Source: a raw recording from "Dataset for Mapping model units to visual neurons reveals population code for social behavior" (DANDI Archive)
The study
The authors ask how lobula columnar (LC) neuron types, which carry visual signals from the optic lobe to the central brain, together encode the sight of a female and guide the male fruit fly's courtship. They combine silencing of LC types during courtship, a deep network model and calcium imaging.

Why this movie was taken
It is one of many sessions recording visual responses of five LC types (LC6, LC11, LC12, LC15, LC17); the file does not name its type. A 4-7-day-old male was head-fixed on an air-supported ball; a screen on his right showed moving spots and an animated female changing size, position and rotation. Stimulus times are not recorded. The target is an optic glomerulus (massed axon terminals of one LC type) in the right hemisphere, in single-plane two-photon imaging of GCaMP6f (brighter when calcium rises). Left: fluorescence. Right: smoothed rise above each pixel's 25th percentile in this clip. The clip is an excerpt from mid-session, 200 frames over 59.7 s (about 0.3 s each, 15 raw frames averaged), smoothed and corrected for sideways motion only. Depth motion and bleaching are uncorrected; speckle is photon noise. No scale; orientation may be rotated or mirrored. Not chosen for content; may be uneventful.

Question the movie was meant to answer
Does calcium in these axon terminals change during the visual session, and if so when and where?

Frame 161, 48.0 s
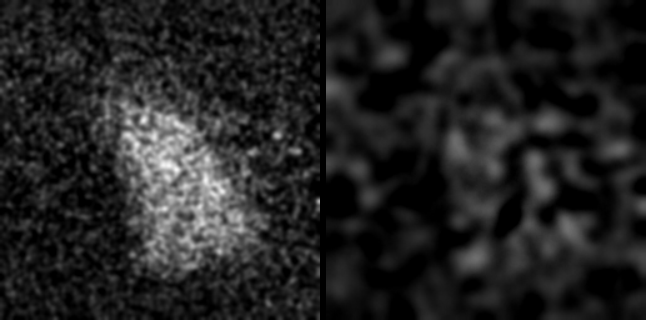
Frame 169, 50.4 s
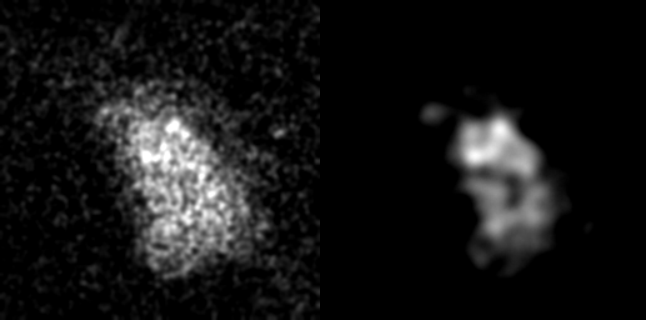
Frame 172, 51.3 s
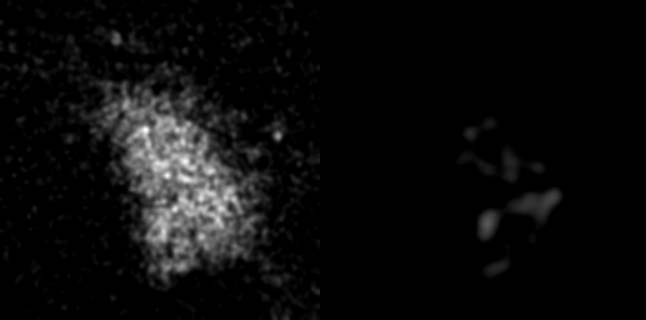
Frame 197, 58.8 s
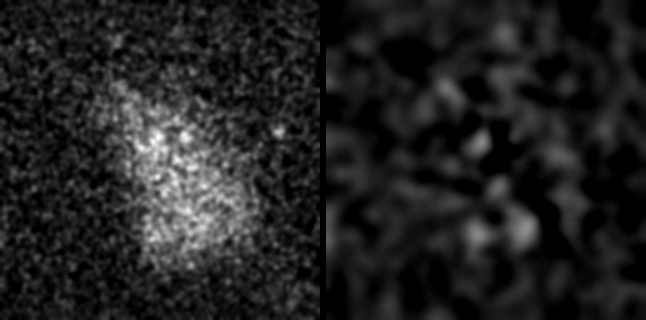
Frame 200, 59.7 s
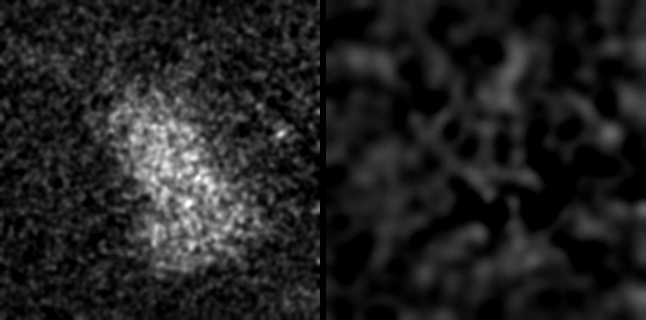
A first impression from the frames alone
Field-wide darkening starts one sample before the terminals rise. Frames: the surroundings begin to dim at 49.8 s, reach their lowest level by 50.7 s, and recover at 51.9 s; the terminals rise from 50.1 s. The glomerulus gains signal while the field loses it, so the loss looks subtractive, as less stray screen light would be, rather than a laser-power drop, which would dim both. Inference: a large dark, expanding or dimming stimulus may have driven these cells with a delay within about one sample. My notes record similar pairings in other recordings of this dataset, but not every time.

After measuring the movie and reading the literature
Dip in stray screen light marks a response
For two seconds the picture around the nerve endings darkens, most likely because a large black spot cuts the stray light from the fly's screen, and the nerve endings brighten within about a third of a second, an ordinary visual response whose exact trigger cannot be checked here.

A male fly watched a screen while calcium was imaged in axon terminals of one unnamed lobula columnar type. There is no stimulus log here, so what was on the screen is inferred throughout.

Seen: in this clip's one deep event, background falls from frame 167 (49.8 s), bottoms at 50.7 s about 10 raw units down, and is back by 52.2 s. Frame 167 is already about 3 SD low while the terminals are flat. They then rise 16% at 50.1 s and 35% at 50.4 s; even the lower bound, taken from clipped pixels, is 15% and 31%, against at most 11% elsewhere at 20-49 s. The raw terminals brighten too. From 51.3 s on, the size of the excess depends on the light correction.

The loss is a subtraction spread over the field: equal at all distances, and separable within the glomerulus from a gain increase in frames 169-171. That argues against falling laser power. Detector drift or another leak is less easily excluded. A second, shallower dip at 56.4-57.6 s leaves corrected terminals flat; the correction works there, and dimming alone need not excite the cells.

Inferred: the projector (468 nm filter) lies near the 485-555 nm detection band, and black growing spots were shown. A growing spot fits the dip, but speeds of 80, 40 and 20 deg/s fit alike (rms 0.31-0.36), and slow dips in three movies fit no listed spot well. The one-sample order is what a small, growing spot and 0.3 s sampling give, not a neural latency. Expansion, size and dimming cannot be told apart.

Repeats: deep dips in 4 of 5 other movies, 5 events. In 3 of 5 the terminals exceed everything else in their movie; none is clean, since 788 moves, 790 drifts and a separate arc rises in 763. Counting the shallow dip, 4 of 7 dips carry a distinct rise. Movie 765 shows rises without deep dips.

Processing: single plane, so no projection effect. Averaging 15 frames blurs onset by up to 0.3 s; clipping hides depth; depth motion is uncorrected. Excerpting leaves one event. None of these creates opposite changes in field and terminals.

The nearest paper is the source itself, opened in parts: captions say responses to enlarging spots are plotted for LC15 and response magnitudes for all five types. Dark-loom responses of LC6 were known, and loom responses of LC12 and LC17 glomeruli are in a check. What remains is technical: a possible stimulus marker, and an offset of about a quarter of the signal.

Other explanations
1. Laser-power drop (0.02). Against: loss equal at all distances, raw glomerulus rises, particle not dimmer (weak test).
2. Detector offset change or unrelated light leak (0.05). For: would also be subtractive and uniform. Against: about 2 s events with repeatable ramp or step shapes in 5 of 6 flies; no log to exclude it.
3. Focus motion or correction error makes the rise (0.08). For: 763's arc rises too; depth motion is uncorrected. Against, here: uncorrected rise at 50.1-50.4 s, lower-bound excess up to 31%, shape correlation 0.80-0.88, flat corrected signal in the second dip.
4. Dimming, not expansion, drives the cells (0.3, nested within the main explanation). For: LC6 responds moderately to luminance-matched darkening. Against: peak is one sample before full darkness, then declines; shallow dip gives no rise. Undecided.
5. Chance coincidence with spontaneous activity (0.04). Against: 0 of 152 overlapping windows in this clip match it; but one event only.

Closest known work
Nearest: PMC11136655 (opened in parts): same data, stimuli and response class. Left as new: only the stray-light trace as a stimulus marker and offset.
PMC5293491 Wu et al. 2016 (opened in parts): LC6 and LC16 glomeruli respond to dark looming discs, less to matched darkening. Differs: other display, slower loom (r/v 550 ms).
PMC7744102 Morimoto et al. 2020 (opened in parts): LC6 responds to dark loom, darkening alone and edge motion alone. Differs: identified type.
PMC9651947 Turner et al. 2022 (opened in parts): loom responses across glomeruli, including LC6, LC12 and LC17. Differs: simultaneous pan-glomerulus imaging.
PMC7515906 (Sci Rep 2020; search result only, not opened): optical filters allowing visual stimulation during two-photon imaging in Drosophila, the same technical problem.

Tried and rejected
First fit preferring 80 deg/s (0.35 against 0.56) withdrawn: it allowed four screen sizes and a fixed 2 s; with ten sizes and free duration speeds are not separable. Reading sudden dips as looms withdrawn. 763 as a clean repeat withdrawn because its arc rises too. Particle test downgraded. Displayed background means replaced by a censored fit, itself biased by up to 0.8 units. Dip depth in the darkest frames of 763 and 788 not measurable (nearly all pixels clipped). Glomerulus-background correlation over whole movies uninformative, -0.12 to 0.47. Movie 765: background low at 20-28 s without a rise, and rises at 11 s and 50 s without a deep dip, so rises do not require a deep dip.

